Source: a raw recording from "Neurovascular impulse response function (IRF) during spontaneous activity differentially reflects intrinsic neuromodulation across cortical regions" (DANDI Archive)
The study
The authors image the dorsal cortex of awake, head-fixed mice during spontaneous activity, recording neuronal calcium, a neuromodulator (norepinephrine or acetylcholine) and hemoglobin together with pupil size, whisking and body movement, to study how neuronal activity relates to blood vessel changes.

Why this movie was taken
It is one of many resting-state recordings made to compare this coupling across arousal states and cortical regions; the excerpt was not chosen for any event. Female Thy1-jRGECO1a mouse, acetylcholine sensor, no stimulus. One of two imaged hemispheres, front up, midline at left. Four simultaneous panels of one field, brighter meaning more, left to right: neuronal calcium (jRGECO1a dF/F); acetylcholine (GRAB-ACh dF/F); total hemoglobin change (blood volume); deoxyhemoglobin change. 187 frames over 37.2 s, about 0.2 s apart, each averaging two 10 Hz frames; smoothed, fixed contrast per panel, black outside the brain mask; no motion or bleaching correction by the movie's preparers. Single cells are not resolved; scale not recorded. Vessel outlines or dimming in panels 1-2 can be artefacts. Separately recorded pupil diameter (run median 0.28) was 0.42-0.44 until 4.5 s, about 0.3 from 6 s and 0.24-0.28 after 25 s; whisking stayed low (at most 0.15 of maximum 1.00 in 1.5 s means).

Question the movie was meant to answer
How do calcium, acetylcholine, blood volume and deoxyhemoglobin vary over space and time during spontaneous activity, and how do they relate to one another and to arousal?

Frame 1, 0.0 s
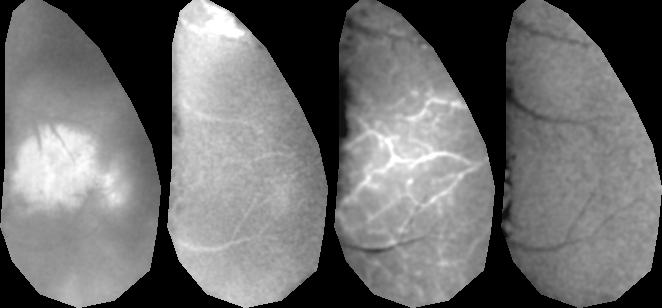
The dorsal cortex of an awake mouse is at work here, with pyramidal neurons, cholinergic input and blood supply read out together. Spiking raises calcium in the jRGECO1a-expressing neurons. Basal forebrain axons release acetylcholine, reported by GRAB-ACh, more strongly during arousal. From other work, active neurons and their neighbours signal arterioles to dilate, so blood volume rises over about a second and fresh inflow usually exceeds oxygen use, washing out deoxyhemoglobin. The recording asks how tightly these steps stay coupled, across regions and arousal levels, without a stimulus.

The animal starts fairly aroused, with its pupil well above the run median but little whisking. Calcium is raised across the whole hemisphere, most strongly in one sharply bordered central-medial territory and a smaller lateral patch, probably limb somatosensory cortex, while frontal and posterior neurons are less active. Acetylcholine is also raised everywhere and is highest at the frontal pole, although the abrupt edge there could be uneven sensor signal or artefact. Branching pial vessels, probably arteries entering laterally, hold extra blood over and around the active territory, so they are probably dilated by activity before the excerpt. Deoxyhemoglobin is about 3 µM below baseline throughout the tissue and lower still in the veins draining toward the midline, as expected if supply is outrunning consumption well beyond the most active territory.

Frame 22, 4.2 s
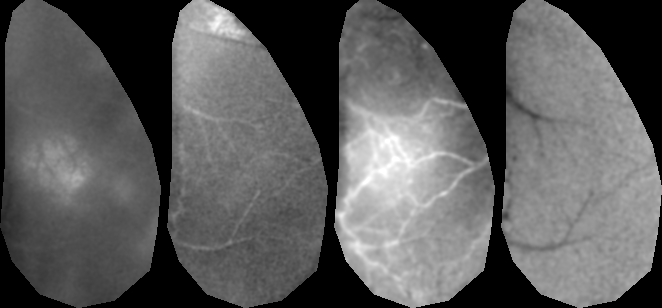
The neurons end a sustained bout of activity, and their blood supply lags behind. The central-medial population stays strongly active until about 4.0 s, then loses more than half of its raised calcium within 0.2 s. The lateral patch fades by 0.8 s and only partly recovers near 3 s, while posterior neurons fire two extra bouts near 1.0 and 3.2 s, so these territories are not locked together. Acetylcholine peaks near 1.0 s and roughly halves across the hemisphere before that collapse, while the pupil is still wide, then drops again in the same step. This fits waning cholinergic drive, but doesn't show that it caused the drop.

Blood volume jumps by 0.4 s, then settles into a diffuse rise over the recently active tissue that persists after calcium falls, as expected if dilation outlasts spiking. Deoxyhemoglobin dips across the hemisphere, to about 5 µM below baseline near 1.0 s and most in the veins and near the midline, then recovers. That breadth suggests arousal-related or systemic flow as well as local demand, though paired vessel edges suggest brain movement exaggerated the early jump. Deoxyhemoglobin recovers while central volume stays high, so flow is probably already slowing as blood lingers in the vessels.

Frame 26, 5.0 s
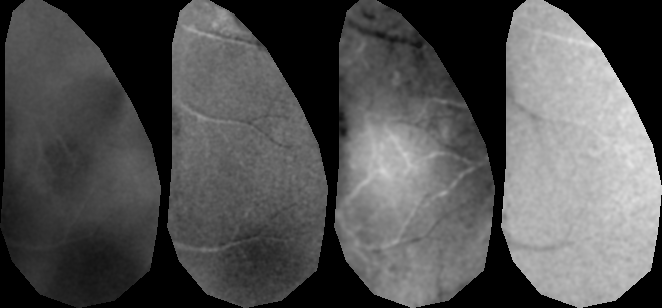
The cortex is dropping out of its active, aroused state, and its blood supply is now following. The central-medial neurons lose nearly all their raised calcium by 4.6 s and are dimmer than their surroundings by 5.0 s. Their firing has probably stopped together, since jRGECO1a fades over a few hundred milliseconds and can't show an earlier halt. Lateral neurons dim less. Acetylcholine also falls, most clearly at the frontal pole and posteriorly, as the pupil leaves its wide plateau. Calcium dips in the same posterior patch, which could mean shared quieting or a common optical artefact.

Blood volume shrinks more slowly, from the frontal, lateral and posterior margins inward, and stays highest over the formerly active territory. Arteries are probably constricting again, with local dilation outlasting the spikes. Deoxyhemoglobin rises hemisphere-wide, most at the lateral edge, and the veins lose much of their deficit. This supports slowing inflow while tissue keeps extracting oxygen, though paired vessel edges show that some contrast is movement.

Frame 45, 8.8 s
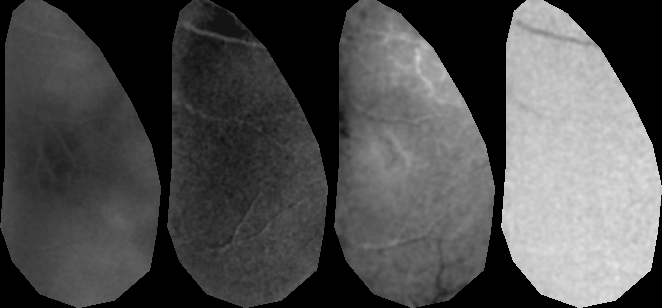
The cortex is settling into a less aroused state, and activity and blood supply are shifting out of the central-medial territory. Acetylcholine keeps falling, lowest at the frontal pole and centrally, as the pupil narrows to about 0.3. Central-medial neurons stay suppressed, while frontal and lateral neurons fire in brief bouts from about 6.4 s, again near 7.5 s and most strongly at 8.2–8.6 s along the lateral margin, before fading by 8.8 s. Cortical activity has therefore been redistributed rather than simply shut off.

Frontolateral vessels, probably arterial branches, fill progressively from about 6.6 s and hold over 2 µM of extra hemoglobin by 8.6 s, following the bouts beneath them, consistent with local neurovascular coupling. Blood volume over the old territory drains slowly. Posterior volume dips around 6.8–7.6 s, after the posterior calcium dip, which favours real quieting over an optical artefact.

Deoxyhemoglobin peaks in tissue and veins at 5.6–6.2 s, probably because inflow slowed faster than oxygen use, then partly recovers. The matching dark veins in the acetylcholine signal are probably hemoglobin absorption.

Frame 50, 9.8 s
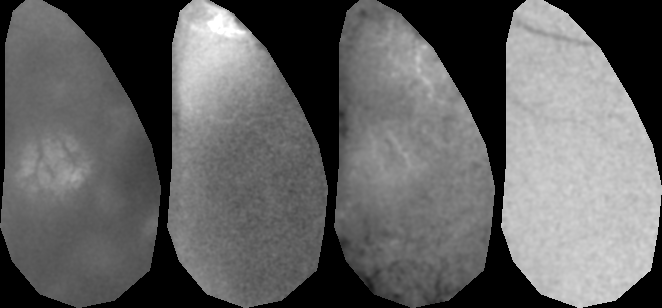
The cortex briefly re-enters a weaker version of its opening pattern, with a burst of cholinergic drive and the central-medial neurons active again. Acetylcholine edges up from about 9.0 s, then surges between 9.4 and 9.8 s, strongest frontally and along the frontal midline. The central-medial neurons are still suppressed at 9.4 s, show patchy calcium at 9.6 s and fill their sharply bordered territory by 9.8 s, at less than half their opening level. That order fits cholinergic input helping to release them, though a shared arousal signal could drive both. The frontal pole swings from the lowest to the highest acetylcholine signal, so sensor signal is probably exaggerated there.

Lateral neurons flare at 9.0 and 9.6 s and fade in between, so their activity still comes in brief bouts.

Blood supply hasn't answered the burst yet: central-medial volume is almost unchanged, as expected if dilation lags spiking, while the frontolateral arterial branches start to empty after 9.0 s. Deoxyhemoglobin declines only slightly.

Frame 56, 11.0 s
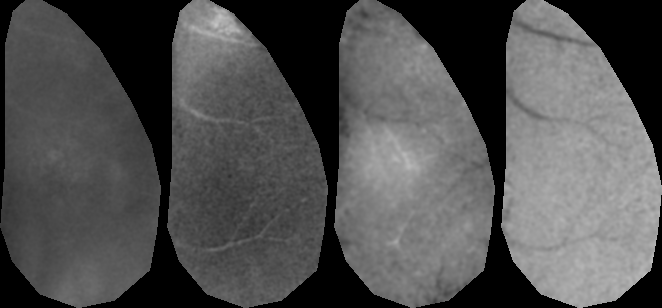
The central-medial neurons are firing in brief synchronized bursts, and fresh blood now reaches them. The burst at 9.8 s is mostly over by 10.0 s. Posterior calcium rises at 10.2-10.4 s, then the central-medial territory refills patchily at 10.4 s, peaks at 10.6-10.8 s and is back near its surroundings by 11.0 s. This resembles slow population up and down states. Acetylcholine declines slowly from its 9.8 s peak but is still raised during the second burst, which therefore didn't need a fresh surge. The pupil averages 0.31 up to 10.5 s and 0.35 over the next 1.5 s, so a modest, short rise in arousal probably accompanies these bursts.

Arterial branches and tissue over this territory gain blood from about 10.4 s, strongest near 11.0 s, roughly a second after the first burst, as local coupling predicts. Frontolateral branches empty. Deoxyhemoglobin falls hemisphere-wide, most in the veins, so inflow probably outruns oxygen use well beyond the bursting area. Paired vessel edges at 10.0-10.4 s suggest brain movement, while bright veins in the acetylcholine signal probably reflect reduced hemoglobin absorption.

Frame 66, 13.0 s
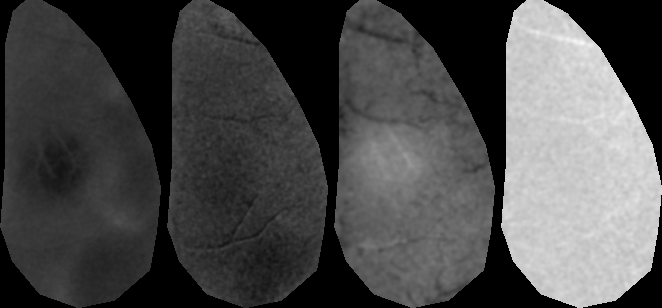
The cortex is passing from over-supply to a hemisphere-wide drop in inflow, and its central-medial neurons fall silent around one more short release. Blood volume over that territory peaks near 11.2 s, after the bursts, then slowly drains there and falls more sharply frontally and posteriorly by 12.0 s. Deoxyhemoglobin rises everywhere, fastest between 11.6 and 12.4 s. With total volume mostly falling, slowing arterial inflow explains this better than extra oxygen use. Lateral vein branches lose their deficit first, and the medial trunk follows by 12.6 s, as expected if oxygen-poor blood drains toward the midline.

Central-medial neurons dim by 11.6 s, rise above their surroundings again at 12.0–12.2 s, then sink to their lowest at 13.0 s, while a lateral band keeps modest calcium. Acetylcholine surges with that release, reaching more than half of its 9.8 s frontal peak by 12.2 s, and both signals fade together, although paired vessel edges suggest some movement then. Volume hardly answers, and deoxyhemoglobin merely stops climbing. Veins in the acetylcholine signal turn from bright to dark as deoxyhemoglobin rises, strengthening the absorption explanation.

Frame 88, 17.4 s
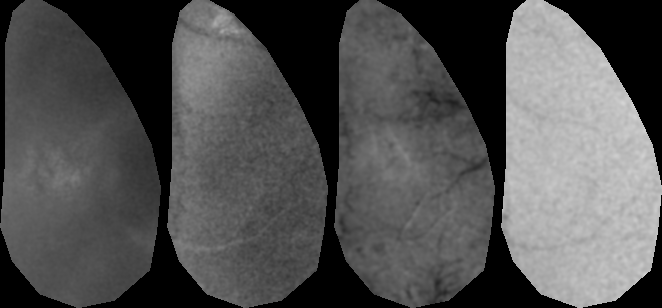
The cortex is alternating between two patterns: lateral and frontal activity while acetylcholine is low, and central-medial activity when acetylcholine rises. With the central-medial neurons still silent, frontal and lateral neurons fire in bouts at 13.6 and 14.4 s and most strongly at 15.0 s along the lateral margin, then fade. Acetylcholine surges along the frontal midline at 15.8 s, and in the same step central-medial calcium rises well above its surroundings. Both fall away, the neurons to deep silence by 17.0 s, and both return together at 17.4 s. This repeated pairing strengthens the link to cholinergic drive, though a shared arousal input remains possible, and the pupil stays near 0.3.

Frontal and lateral blood volume rises by 15.0–15.8 s, within about a second of those bouts, as local coupling predicts, while the old central-medial excess drains until about 14.8 s. Deoxyhemoglobin stays high until about 14.6 s, then falls hemisphere-wide and in the veins to its lowest near 17 s, probably washed out by renewed inflow. Paired vessel edges at 14.4 and 16.6 s suggest movement. By 17.4 s volume is falling again, before any clear vascular response to the new central-medial activity.

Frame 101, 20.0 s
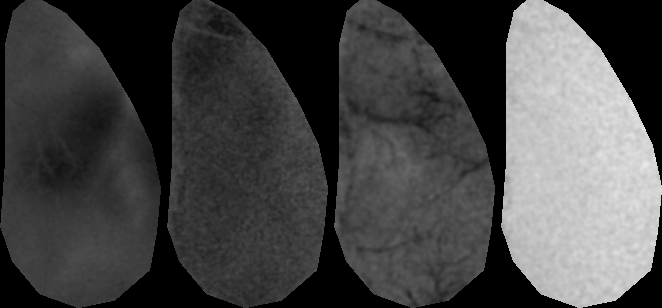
The cortex keeps cycling between short central-medial releases and a low-acetylcholine pattern in which lateral neurons take a brief turn. Central-medial calcium collapses and is deeply suppressed by 18.2 s, as acetylcholine falls. Frontal acetylcholine surges again at 18.4–18.6 s, and these neurons return with it, weakly and alongside a small lateral spot, before being suppressed once more by 18.8 s while the acetylcholine signal is still decaying. The size of a release therefore doesn't follow the size of the frontal pulse closely. Acetylcholine then sinks to its lowest at the frontal pole by 20.0 s, after lateral-margin and posterior neurons flare at 19.6 s. By 20.0 s the lateral flare has faded and suppression extends frontolaterally from the central-medial territory, probably a spreading down state. Near-uniform deoxyhemoglobin and falling volume make absorption an unlikely cause of that local dimming.

Blood volume over the central-medial territory is slightly raised at 18.6–19.0 s and deoxyhemoglobin dips near 18.4 s, consistent with a delayed answer to the 17.4 s activity. Volume then falls widely, most clearly in the frontolateral vessels, while deoxyhemoglobin climbs hemisphere-wide, so inflow is probably slowing again. The latest lateral flare has no clear vascular response yet.

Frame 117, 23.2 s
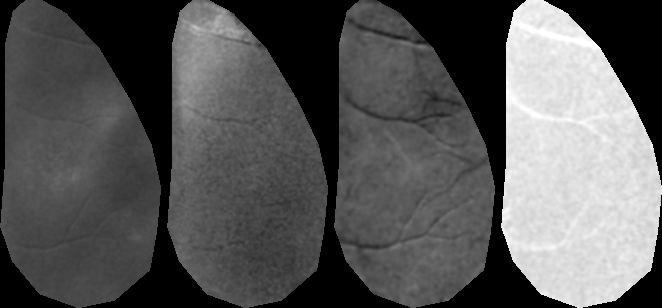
The central-medial neurons are released twice more with acetylcholine surges, and between them activity appears to travel toward their territory from the lateral margin. Frontal acetylcholine jumps at 20.2 s and central-medial calcium rises above its surroundings in the same step, fading by 20.6 s. Lateral-margin neurons then flare at 21.6 and 22.0 s, and calcium spreads medially into an uneven patch by 22.2 s. By 22.6 s lateral neurons have dimmed behind an oblique band at the central-medial border, while a new acetylcholine pulse lifts the territory only to the level of its surroundings. Both signals dip at 23.0 s and rise together at 23.2 s. This resembles a slow cortical wave, so the alternating patterns may sometimes be linked by spread, and acetylcholine may help the wave enter or simply coincide.

Deoxyhemoglobin peaks near 20.6 s and falls hemisphere-wide by 21.6 s as blood volume rises, about a second after the 20.2 s release, so renewed inflow probably washes it out. It then climbs again to about 23.0 s as frontolateral volume drops. No clear volume rise follows the lateral flare, so coupling there is weak or masked by hemisphere-wide flow changes, with paired vessel edges at 23.2 s adding movement.

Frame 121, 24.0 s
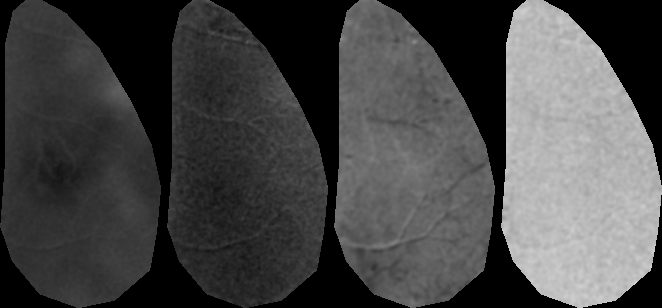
The central-medial neurons shut down again as the acetylcholine pulse decays, and fresh blood then arrives across the hemisphere. Their calcium loses most of its modest rise by 23.4 s and is suppressed by 23.6 s. Frontal acetylcholine is still well raised at 23.4 s, close to baseline by 23.6 s and at its low by 24.0 s. Acetylcholine withdrawal therefore may not have started this down state, but the sensor's slow decay could produce the same short lag, so the order is unresolved. Suppression then extends frontolaterally as neurons at the frontolateral margin flare near 23.6–24.0 s.

Blood volume rises broadly from 23.4 s, and thin branches, probably arterial, are full over the central-medial territory by 23.8 s, within about a second of its calcium rising. Deoxyhemoglobin drops hemisphere-wide and the veins lose their excess, so widespread inflow probably outruns oxygen use. Similar branches within the calcium dip suggest hemoglobin distorts its fine structure.

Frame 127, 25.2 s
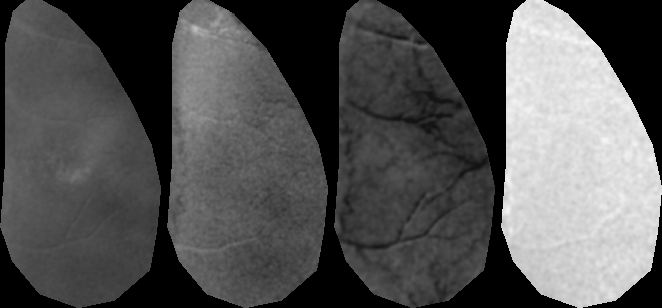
The cortex begins another release of its central-medial neurons just as its blood supply contracts. Until 25.0 s these neurons stay suppressed, with the suppression reaching frontolaterally, while surrounding populations take brief turns: posterolateral at 24.2–24.4 s, frontolateral at 24.6 s, and frontal and lateral at 25.0 s. By 25.2 s a small central patch gains calcium and the dark territory fills in. Acetylcholine surges in the same step, strongest along the frontal midline, so which came first can't be resolved. The pupil average stays at or below 0.29, so the surge comes with no sustained dilation, though a brief one could be hidden in a 1.5 s mean.

Blood volume falls from 24.4 s, with the frontolateral and lateral arterial branches emptying most, despite the recent frontolateral flares. Hemisphere-wide constriction, or the undershoot after the previous filling, is probably overriding local coupling, and it begins before the acetylcholine surge. Deoxyhemoglobin climbs everywhere as inflow slows. Paired edges at the frontal vessel suggest some movement.

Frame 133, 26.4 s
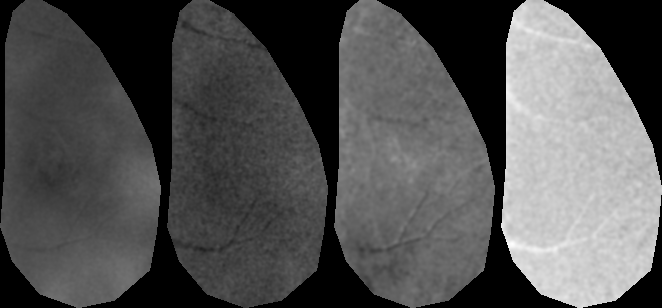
The central-medial neurons complete the release that began at 25.2 s, firing in two short bursts before shutting down again. Their calcium spreads from the central patch by 25.4 s alongside lateral and posterolateral spots, weakens at 25.6 s, returns by 26.0 s and is below its surroundings at 26.2 s. Frontal acetylcholine peaks with the first burst, dips to less than half, edges up again with the second, then falls from 26.2 s to a low by 26.4 s. Cholinergic tone that stays partly raised may permit repeated up states but doesn't hold the neurons continuously active. Posterior, then lateral-margin, neurons remain active as the center falls silent.

Blood supply recovers about a second after the first burst: the frontolateral arterial branches lose their deficit and volume becomes highest centrally, consistent with local coupling on a broader refill. Deoxyhemoglobin peaks around 25.4–26.0 s, then washes out of tissue before veins. The posterior vein darkens in the acetylcholine signal as its deoxyhemoglobin rises, so deoxyhemoglobin absorption probably sets that artefact.

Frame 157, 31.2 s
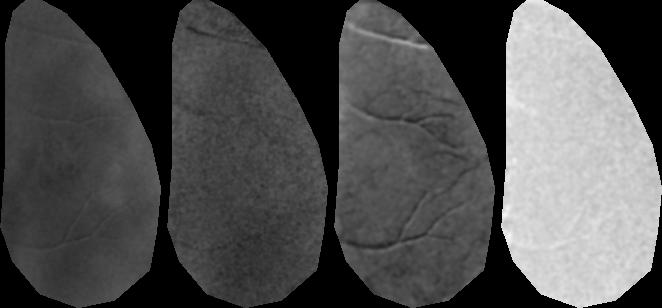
The cortex, its pupil now a little narrower, keeps swinging between central-medial silence and short releases. These neurons recover briefly at 27.4 s, fall to deep suppression that reaches frontolaterally by 28.0–28.8 s, recover at 29.2–29.4 s, are silent at 30.0–30.6 s, and are released most strongly at 30.8 s before fading by 31.2 s. Surrounding populations fire in the silences: posterolateral neurons at 27.2 s, the lateral margin strongly at 28.4–29.2 s and frontolateral neurons at 30.6 s. Frontal acetylcholine is lowest at 27.2, 28.8 and 30.6 s and peaks at 27.6, 29.4 and 30.8 s, with or just after each release. At 29.2 s the neurons are already recovering while acetylcholine has barely begun to rise, so a cholinergic surge may accompany release rather than start it.

Frontolateral arterial branches are most depleted at 27.4–27.8 s, then slowly refill. Lateral volume rises from its 27.4 s deficit to about 0.4 µM above baseline by 29.4–29.8 s, more than elsewhere and about a second after the lateral flare begins, as local coupling predicts. Deoxyhemoglobin climbs to about 27.8 s, stays high until 29.6 s, then eases as veins lose their excess; paired vessel edges at 31.2 s make later volume changes uncertain.

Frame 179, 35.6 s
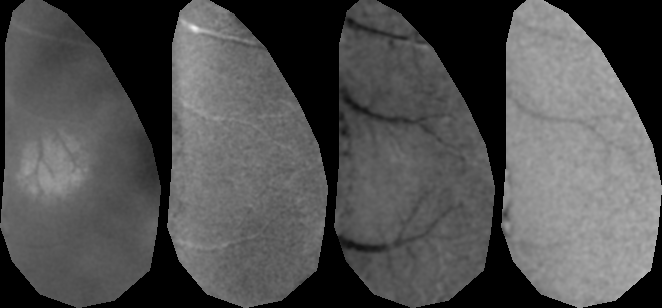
The cortex breaks into its strongest releases since the pupil narrowed. Central-medial neurons are suppressed at 31.4–32.6 s while frontolateral neurons flare, become active at 32.8–33.0 s together with that frontolateral patch, and fall silent at 33.8–34.2 s, when most of the hemisphere dims. The lateral margin flares at 34.2–34.4 s, and the sharply bordered territory then fires at 34.6 s, the largest release since the opening bout, and again at 35.6 s. Frontal acetylcholine surges at 33.0, 34.6 and 35.6 s, the last two broadly. At 32.8 s the neurons are already active while frontal acetylcholine is still low, so release can slightly precede the surge. Whisking averages 0.15 around the last two releases, the highest of the excerpt, so a slight rise in arousal may drive both despite a small pupil.

Deoxyhemoglobin peaks near 33.2 s, rebounds with the 34.6 s release, then drops steeply by 35.6 s, about a second later. With little tissue volume gain, faster flow is likelier than pooling. Total hemoglobin darkens sharply along the vessels at 35.6 s, which may partly be movement. Veins in the acetylcholine signal flip from dark to bright, again favouring deoxyhemoglobin absorption.

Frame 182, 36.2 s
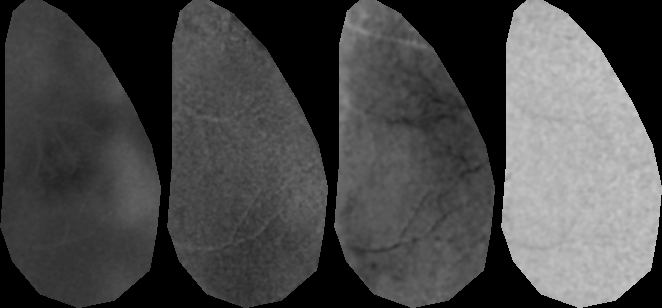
The central-medial neurons shut down as abruptly as they were released, and activity shifts to the lateral margin. Their calcium shrinks to a weak core by 35.8 s, matches its surroundings by 36.0 s and is suppressed by 36.2 s. Frontal acetylcholine is still high at 35.8 s, halves by 36.0 s and is near baseline by 36.2 s, so its withdrawal may not have started this down state, but sensor decay alone could give that lag. Lateral-margin neurons, silent at 35.6 s, flare by 36.0–36.2 s. The acetylcholine signal there holds up while it falls elsewhere, perhaps through local release or crosstalk from calcium fluorescence, which contributes 3–9% of the green signal in a closely similar imaging system (PMC11177117).

Blood volume stays relatively high centrally while the frontolateral and posterior arterial branches empty. Deoxyhemoglobin rises hemisphere-wide and veins lose their deficit, so constriction is probably slowing inflow; the lateral flare is too recent for a vascular response. The dark venous trunks in total hemoglobin vanish within 0.2 s, too fast for vessel filling, so movement probably contributed much to that pattern.

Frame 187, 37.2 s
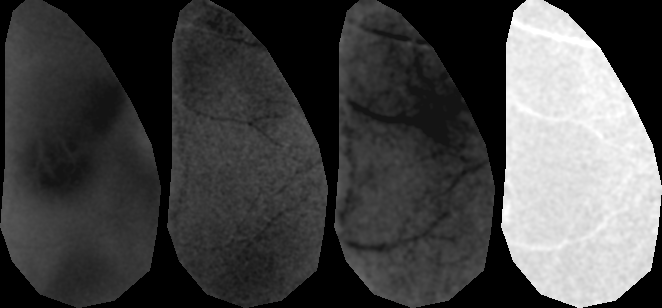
The cortex ends the recording in deep, shifting suppression while its blood supply contracts. The lateral flare fades by 36.6 s as central-medial and frontolateral neurons quiet, then recurs weakly at 36.8 s. At 37.0 s silence engulfs the central, medial and posterior cortex, but by 37.2 s calcium has recovered across much of the posterior part. Hemoglobin changes too slowly to produce this reversal, so it is probably a brief, widespread down state. Frontal-midline acetylcholine drifts down steadily throughout, to 1.5% below baseline at 37.2 s, so waning cholinergic tone could contribute, although no sharp drop marks the onset of the silence.

Blood volume drains throughout, most in the frontolateral vessels, with no absolute refill after the lateral flares. Deoxyhemoglobin climbs steadily in tissue and then in the veins, so constriction is probably slowing inflow and overriding local coupling. The medial trunk of the frontolateral tree loses volume yet gains deoxyhemoglobin, so that trunk is probably a vein overlapping the arterial branches. Veins again darken in the acetylcholine signal, as deoxyhemoglobin absorption predicts.

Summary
Pyramidal neurons signal active through calcium, acetylcholine accompanies changes in their state, and arterioles supply the tissue, with a lag and largely hemisphere-wide. With the pupil wide, the central-medial territory, probably limb somatosensory cortex, stayed strongly active until about 4.0 s, with raised acetylcholine, high blood volume and low deoxyhemoglobin. By 5.0 s these neurons had shut down and acetylcholine was falling; blood volume drained more slowly. As the pupil narrowed, the territory alternated between silence (8.8, 13.0, 20.0, 30.4 s) and about fifteen brief releases, one to four seconds apart (such as 9.8, 15.8, 20.2, 25.4, 30.8 and 34.6 s), while lateral and frontal neurons often flared during the silences. Nearly every release came with acetylcholine rising along the frontal midline. On average, blood volume rose about 0.6–1 s after a release and deoxyhemoglobin fell about a second after it. By 37.2 s calcium, acetylcholine and blood volume were low and deoxyhemoglobin high. Neither fluorescent signal declines after 13 s, so bleaching doesn't explain the change of state.

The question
The movie answers partly. Calcium is regional and fast; acetylcholine is broader and strongest frontally, although in another mouse of the dataset it is strongest centrally, so sensor distribution may set that pattern; blood volume combines local and widespread changes; deoxyhemoglobin is mostly hemisphere-wide. Fifteen frontal acetylcholine surges follow 9 s: fourteen coincide within 0.2 s with a central-medial release, and the one at 22.8 s lifts these neurons only to the level of their surroundings. The converse is looser: the 10.8 s burst had no fresh surge. Local volume gains at 8.6, 11.0, 15.4 and 29.4 s fit delayed coupling, whereas the flare at 36.2 s brings no absolute refill. Deoxyhemoglobin often opposes volume, but before 4.2 s it recovers while volume stays high. The wide-pupil state at 0.0 s contrasts with 20.0 and 37.2 s, yet this is one arousal decline with little whisking. Movement and hemoglobin absorption limit causal claims.

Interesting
1. The central-medial territory switches as a unit, sometimes after activity approaches from the lateral margin (21.6–22.6 and 28.4–29.4 s). Local recurrent or thalamic circuits could synchronize it. I am confident of the switching, less so of the spread. Faster imaging with electrodes in cortex and thalamus, plus thalamic silencing, would test this.

2. Acetylcholine and central-medial calcium rise together within a 0.2 s frame, with the neurons slightly ahead at 29.2 and 32.8 s, and acetylcholine trails only as both decay. A common arousal input could drive both, or each could help the other. Confidence in the pairing is high, but in any order low, because slow sensor decay would produce the trailing. Imaging calcium in cholinergic axons, or holding their firing up optogenetically, would show whether silences still occur.

3. Brief acetylcholine surges, such as 25.2 and 35.6 s, come without a wide pupil, whereas the sustained rise at the start comes with one. Other work ties longer dilations to sustained cholinergic axon activity (PMC5105162), so the pupil may be too slow to follow each pulse. Confidence is moderate: the pupil data are 1.5 s means, and the pair at 34.6 and 35.6 s coincides with the excerpt's highest whisking. Event-aligned pupil and whisker traces across runs and a ligand-insensitive sensor control would test it.

